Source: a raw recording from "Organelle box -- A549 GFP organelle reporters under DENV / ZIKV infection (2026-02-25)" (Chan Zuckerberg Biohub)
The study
Live A549 human lung adenocarcinoma cells, each well carrying one GFP-tagged organelle marker, were imaged in 3D on a spinning-disk confocal every 6 h in two uninfected wells, one Dengue-virus well and one Zika-virus well.

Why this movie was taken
It is one of 9 fields from Dengue well C1 for the EDC4 marker, part of a systematic collection and not chosen for any event; fields may overlap and are not independent replicates. Left panel: GFP-tagged EDC4, a P-body marker, as the archive's maximum projection, which may not span the whole cell depth (gamma 0.7, fixed contrast, brightest parts may saturate). Right panel: label-free phase of the same field, one plane, reconstructed from brightfield. 0.352 µm per pixel. Only 4 frames, at 0, 6, 12 and 18 h after the first frame; filming began a few hours after virus was added, exact delay and dose not given. No channel shows which cells are infected. Cells can move, divide or detach unseen between frames. Bleaching, drift and focus are not corrected.

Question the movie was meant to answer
Over 18 h in a Dengue-exposed well, do the distribution and brightness of EDC4-GFP, and the shape, number and condition of the cells, change or stay the same, and how do they compare with uninfected and Zika wells?

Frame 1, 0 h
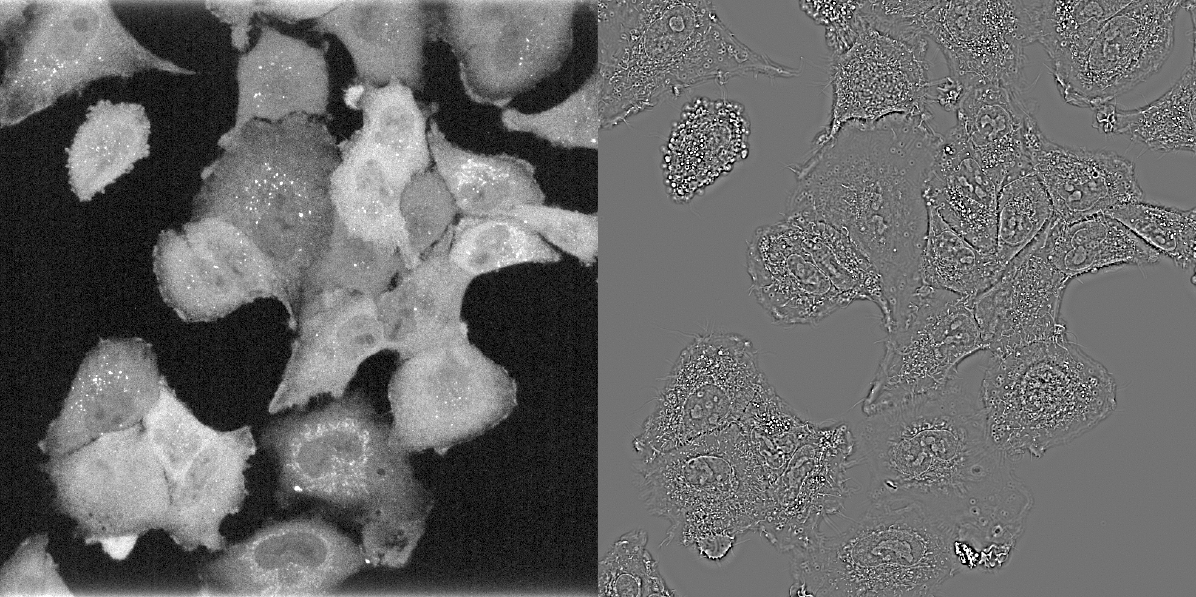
EDC4 is a scaffold of the mRNA decapping machinery: it binds the decapping enzyme DCP2 and, together with its cofactor DCP1A, other proteins and untranslated mRNA, condenses into P-bodies. These membraneless granules exchange with a large soluble cytoplasmic pool and shift with translation, stress and the cell cycle. Dengue is a positive-strand RNA virus that replicates on remodelled ER in the cytoplasm, and in other cells Dengue and West Nile viruses have been reported to reduce P-bodies or divert their components (PMC4974515). The series asks whether that happens here, though nothing marks which cells are infected.

At this point the A549 cells still hold assembled P-bodies: most show a diffuse EDC4-GFP haze, dimmer over many nuclei, with discrete puncta ranging from almost none to dozens per cell. Overall brightness also differs between neighbours, probably from uneven expression. A few cells instead carry dense, fine signal around the nucleus; this could be clustered P-bodies, but autofluorescent lysosomes or tag in other compartments could look similar.

Most cells are well spread in cohesive islands, with clear nuclei and nucleoli in phase. One isolated cell, or closely apposed pair, is compact and coarsely granular with a beaded margin, so it is not fully spread; uninfected wells contain the same form, so it is not a sign of Dengue. Since virus was added hours earlier, this is not an uninfected baseline, and such variation cannot yet be assigned to Dengue.

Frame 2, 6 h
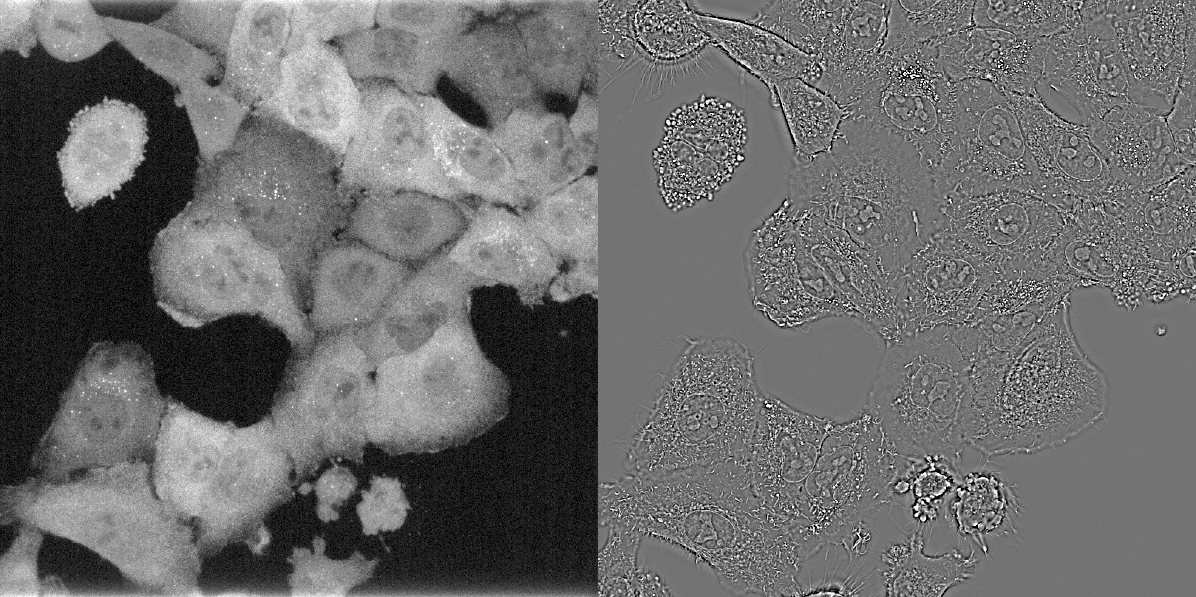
The A549 layer is still moving, spreading and cycling rather than collapsing: cells in the upper island have rearranged and closed most of the gaps between them, cell cover has risen from about 55 to 64% of the field, and nuclei and nucleoli remain clear in phase. One cell at the edge of the field is dividing: it has rounded up on retraction fibres, and a bar that excludes EDC4-GFP marks its metaphase plate. A few small EDC4 puncta remain in it.

P-bodies persist, but many cells now show fewer or fainter EDC4 puncta over a still-strong diffuse pool; clear puncta fall from about 7 to 2 per 1,000 µm² of cell. The large dim cell and a few others keep distinct clusters. Some EDC4 may have returned to the soluble pool, as reported for flaviviruses elsewhere, but uninfected wells also lose puncta over these hours as their cells spread, so cell exchange, flattening, focus or bleaching could account for much of it.

The two lower cells with dense perinuclear signal are no longer recognisable there. Two small, rounded granular bodies, about 16 and 19 µm across, now lie side by side nearby, one with surrounding fragments. They could be dying cells or blebbing daughters just after division; neither can be traced to an earlier cell. The isolated granular body is now clearly two attached cells, with lobed nuclei facing each other across a shared border, probably sisters. None of this can yet be attributed to Dengue.

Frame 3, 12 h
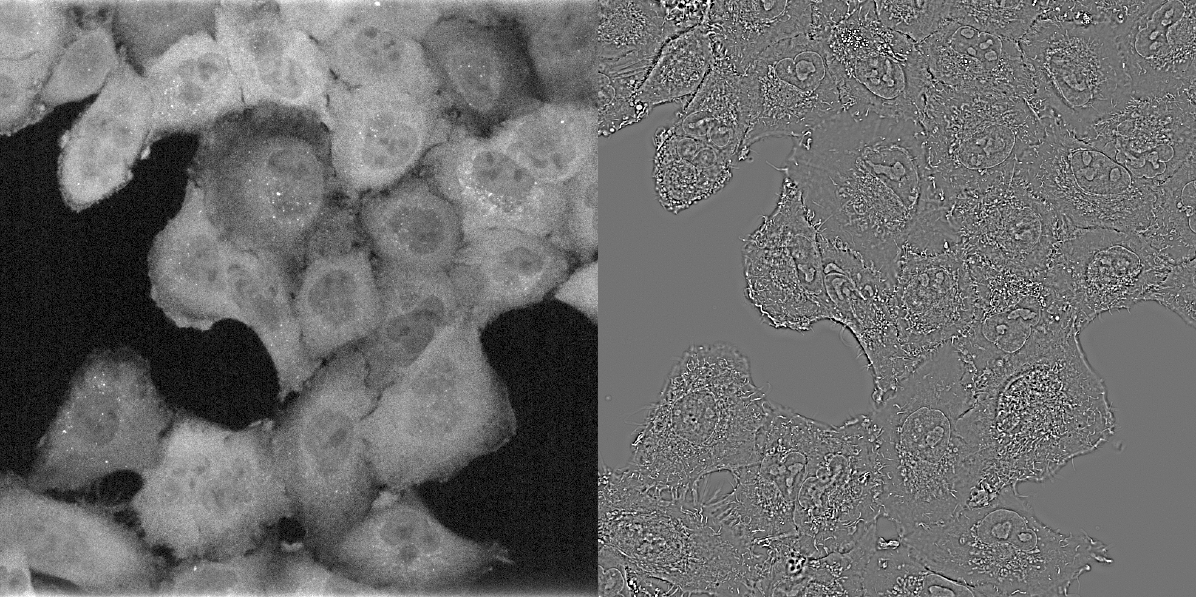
The A549 layer still behaves as a living, motile epithelium, with no broad cytopathic effect: cell cover has reached about 73% of the field, cells keep rearranging within the upper island, and most nuclei and nucleoli stay clear in phase. The granular pair is no longer isolated. An elongated lobe of the island now lies where it was, still with paired lobed nuclei facing each other and a partly granular margin, so the two cells have probably flattened and joined their neighbours; compact granular cells do the same in an uninfected well. The two rounded granular bodies are gone, and a well-spread, tapered cell lies close by; detachment or respreading could explain this, so their death remains unproven.

In the cell beside the large dim one, the nucleus has become folded around a small curved inclusion, where an elongated, smoother nucleus was seen before. Pressure from neighbours or an early vacuole could do this.

P-bodies persist but differ between cells. The large dim cell keeps EDC4 puncta, including one bright one, beside its nucleus, and several neighbours also retain clusters, while many cells show mostly diffuse EDC4. Complete P-body loss has therefore not occurred. The diffuse signal is about a fifth weaker than at the start, which could reflect bleaching, focus or spreading, so a Dengue effect cannot be inferred.

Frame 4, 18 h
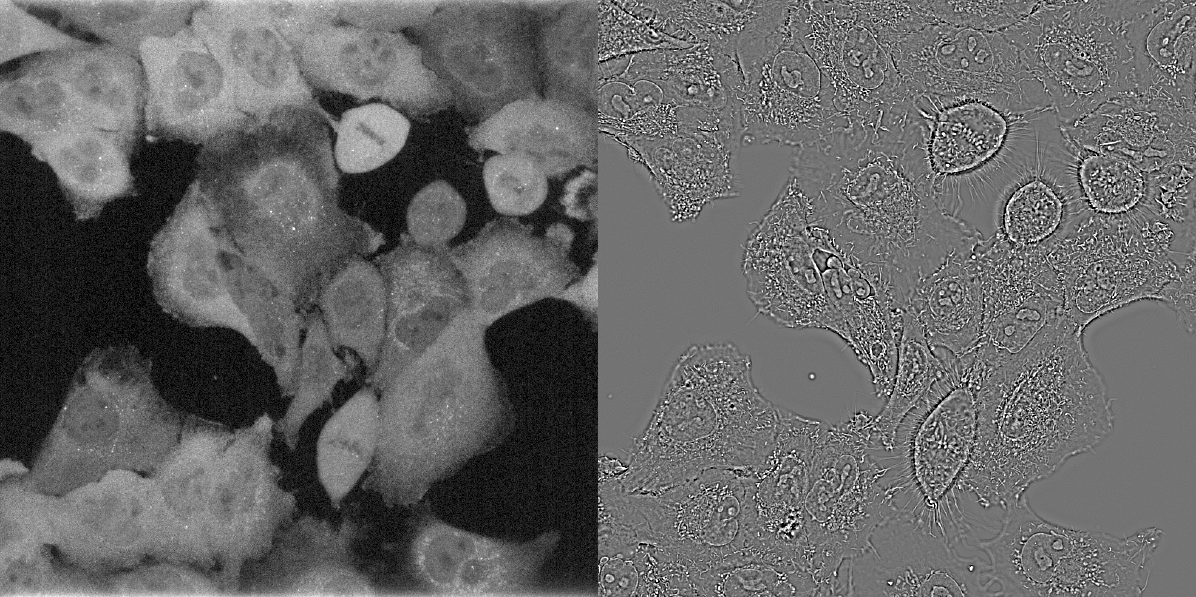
At least two A549 cells are now dividing. Each has rounded up and holds a narrow bar that excludes EDC4-GFP, as expected of chromosomes aligned on a metaphase plate; the lower cell's plate is fainter and more ragged. Phase shows retraction fibres still tethering them to the substrate, so they have pulled in their edges, helping to open gaps in the island (cell cover falls from about 73 to 67%). Their EDC4 is mostly diffuse, with few small puncta. P-bodies, including EDC4 itself, disperse at mitosis in U2OS cells (PMC3534667), so this need not be viral.

Two other cells have also rounded on retraction fibres and show no clear nuclear outline. One keeps a few EDC4 puncta; the other has bright puncta beside irregular patches that exclude EDC4, possibly condensing chromosomes. Both may be entering mitosis, though stress is not excluded. A ragged crescent and a small round body nearby could be a dying cell or a retracting edge.

Beside the large dim cell, the neighbour with the folded nucleus now holds a smooth vacuole-like space that excludes EDC4, pressed against a strongly lobed nucleus. Vacuoles occur in flavivirus-infected cells, but nothing shows that this cell is infected. The tapered cell near the lower edge shows dense, fine perinuclear signal, more clearly than before.

The large dim cell still holds P-bodies, and most cells remain spread. Cell-cycle progression continues in this well, but a Dengue effect needs the uninfected and Zika wells.

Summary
EDC4 scaffolds the mRNA decapping machinery and is shared between a soluble cytoplasmic pool and P-bodies, a balance known to shift with translation, stress and the cell cycle. At 0 h, A549 cells ranged from almost no EDC4 puncta to dozens, over diffuse pools of differing brightness, and a few cells carried dense perinuclear signal. By 6 h the cells had closed most gaps in the upper island, one edge cell was in metaphase, many cells showed fewer or fainter puncta, and two small rounded granular bodies had appeared, either dying or newly divided. By 12 h the layer was still moving, the rounded bodies were gone, an isolated granular pair had probably joined the island, and P-bodies remained in only some cells, including the large dim one. At 18 h two cells were in metaphase with mostly diffuse EDC4, two others had rounded and may have been entering mitosis, and one cell held a vacuole-like space against a lobed nucleus. The large dim cell held puncta in all four frames. Division and migration continued without widespread collapse; which cells were infected is unknown.

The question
The movie answers it partly. Clear EDC4 puncta fall from about 7 to 2 per 1,000 µm² of cell between 0 and 6 h and stay between 1 and 2, so loss is incomplete; median diffuse brightness falls by about 29% over 18 h. Cell cover rises from about 55 to 73% by 12 h, then falls to 67% as cells round, at least partly for mitosis. Possible deaths are few, and net cell number was not measured. Three uninfected fields from two wells also lose 72% to nearly all of their puncta by 18 h while spreading, so the loss itself is not evidence for Dengue. The drop by 6 h is steeper in the two Dengue fields examined (64 and 77%, against 38 to 52%) and they dim more (28 to 29%, against 12 to 18%), but with one Dengue well, moving cells and uncorrected bleaching and focus this is only a lead. The one Zika field examined differs more: it dims by about 42%, keeps a similar punctum density at 0 and 18 h, and shows several heavily vacuolated cells by 18 h. No change here can be attributed to Dengue.

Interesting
First, the metaphase cells at 6 and 18 h have mostly diffuse EDC4, with a few small puncta left. P-bodies disperse at mitosis in U2OS cells (PMC3534667) and may do so here, though rounding also blurs small puncta. I am confident of metaphase, moderately of dissolution. Imaging every few minutes with a DNA dye and endogenous DCP1A staining would test it.

Second, the large dim cell keeps puncta throughout, though fewer than at 0 h, while brighter neighbours often have few. P-body assembly may therefore depend on more than tagged EDC4 level, perhaps on untranslated mRNA; alternatively, dim haze simply reveals puncta better. Confidence is low. Puncta could be counted against total EDC4 and translation, with Dengue NS3 or double-stranded RNA staining to show infection.

Third, many nuclei from 6 h show dark nucleoli within a visible nuclear haze, less evident at 0 h. An uninfected field shows the same change as its cells flatten, so flattening, a changed focal depth or overlying cytoplasm is likelier than viral entry of EDC4 into the nucleoplasm, and could also contribute to the apparent loss of puncta. Full optical stacks with a nuclear marker would distinguish these.

